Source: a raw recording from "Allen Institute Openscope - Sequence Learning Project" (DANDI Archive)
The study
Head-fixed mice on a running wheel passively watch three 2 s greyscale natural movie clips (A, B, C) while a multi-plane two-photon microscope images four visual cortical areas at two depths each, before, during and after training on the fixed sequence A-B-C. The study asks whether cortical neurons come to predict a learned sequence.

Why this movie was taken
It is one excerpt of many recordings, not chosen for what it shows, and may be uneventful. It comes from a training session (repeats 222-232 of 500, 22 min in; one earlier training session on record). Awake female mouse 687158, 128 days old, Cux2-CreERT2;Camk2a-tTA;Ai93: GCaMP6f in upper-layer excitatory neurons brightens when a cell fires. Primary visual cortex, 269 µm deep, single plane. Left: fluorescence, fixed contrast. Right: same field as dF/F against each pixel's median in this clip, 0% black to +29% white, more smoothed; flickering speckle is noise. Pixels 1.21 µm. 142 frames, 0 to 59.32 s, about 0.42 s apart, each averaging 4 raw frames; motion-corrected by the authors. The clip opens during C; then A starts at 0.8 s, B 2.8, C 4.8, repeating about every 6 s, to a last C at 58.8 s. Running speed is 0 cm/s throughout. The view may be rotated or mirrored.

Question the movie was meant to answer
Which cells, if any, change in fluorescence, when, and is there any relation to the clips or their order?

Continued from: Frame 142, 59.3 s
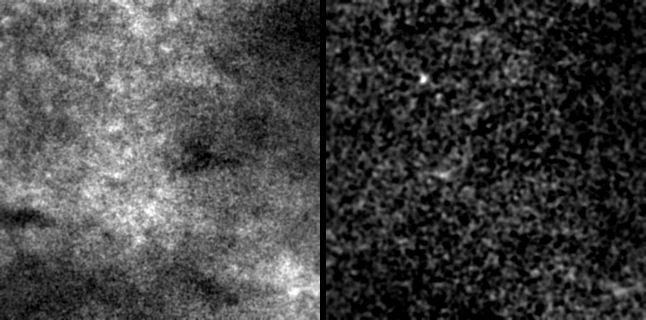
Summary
Upper-layer excitatory neurons in visual cortex integrate layer 4, local and feedback input. Calcium entering with spikes brightens GCaMP6f, which fades over several hundred milliseconds. Over this minute, probable bursts passed among scattered, roughly 12 µm somata, usually raising them 20 to 40% for one or two frames. Cells burst in all three clips, for example at 8.4, 20.2, 26.1 and 44.2 s (A), 13.0 s (C to A), 16.0, 27.8, 34.1, 40.0 and 57.6 s (B), 17.2, 48.4 and 53.9 s (C) and 22.7 s (late B into C). The fullest single frame, with six raised sites, was 27.8 s in B. The neuropil rose and fell together across the whole field, by up to 6% either side of a step. Landmarks stayed in place and image texture did not change with these swings, so axial movement is not needed to explain them, though a very small shift cannot be excluded.

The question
Yes for the first part, and partly for the second. Cells change as listed. There is a relation to the clips, weak in single cells and clearer in the neuropil. The neuropil fell below its median late in A in all ten repeats (by 1 to 4%) and was raised in the second half of B in nine of ten. Among 63 active sites, responses were more alike from repeat to repeat than after shuffling (mean correlation 0.056, against 0 ± 0.009), only for the 6 s cycle and not for other periods. One upper-left cell was raised by 3% or more in the second half of A in eight of ten repeats, though it burst strongly only at 20.2 s. Others returned less reliably: one beside the gap 1.2 to 1.3 s into B at 34.1 and 40.0 s, but in C at 48.4 s; one near the top in B at 40.0, weakly 45.9, and 57.6 s; one on the left around B to C at 17.2, 22.7 and weakly 28.6 and 46.7 s, but also in A at 26.1 s. Such sparse, variable episodes fit other V1 recordings of repeated natural movies (PMC8397750). Anticipation is not shown: the fixed order confounds clip with position. In this mouse's random-order recording the day before, A also ended low and B rose, so the neuropil pattern probably follows clip content rather than learned order.

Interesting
1. The neuropil follows the clips more reliably than single cells do. Pooled axons and dendrites average out single-cell failures, as reported for gratings in mouse V1 (PMC5519560). Confidence is fairly high for the late-A dip and moderate for its cause, since pupil and arousal were not seen. Test: average all 500 repeats and compare with random order and with pupil size.

2. The left cell fires on either side of the B-to-C change: from 22.7 s, just before C, but at 17.2 s only after it. Late-B drive, a C response or an expectation of C could each do this. Confidence is low. Test: replace C with a grey screen or another clip and ask whether it still fires; other work found raised V1 activity when an expected element was omitted (PMC10849505).

3. Groups of cells sometimes brighten in one frame (25.2, 26.1, 27.8, 31.1, 44.2 s). This could reflect shared input or local recurrent connections, but membership changes each time. Confidence is low to moderate. Test: segment cells, subtract neuropil, and compare coincidences with those expected after shuffling repeats.

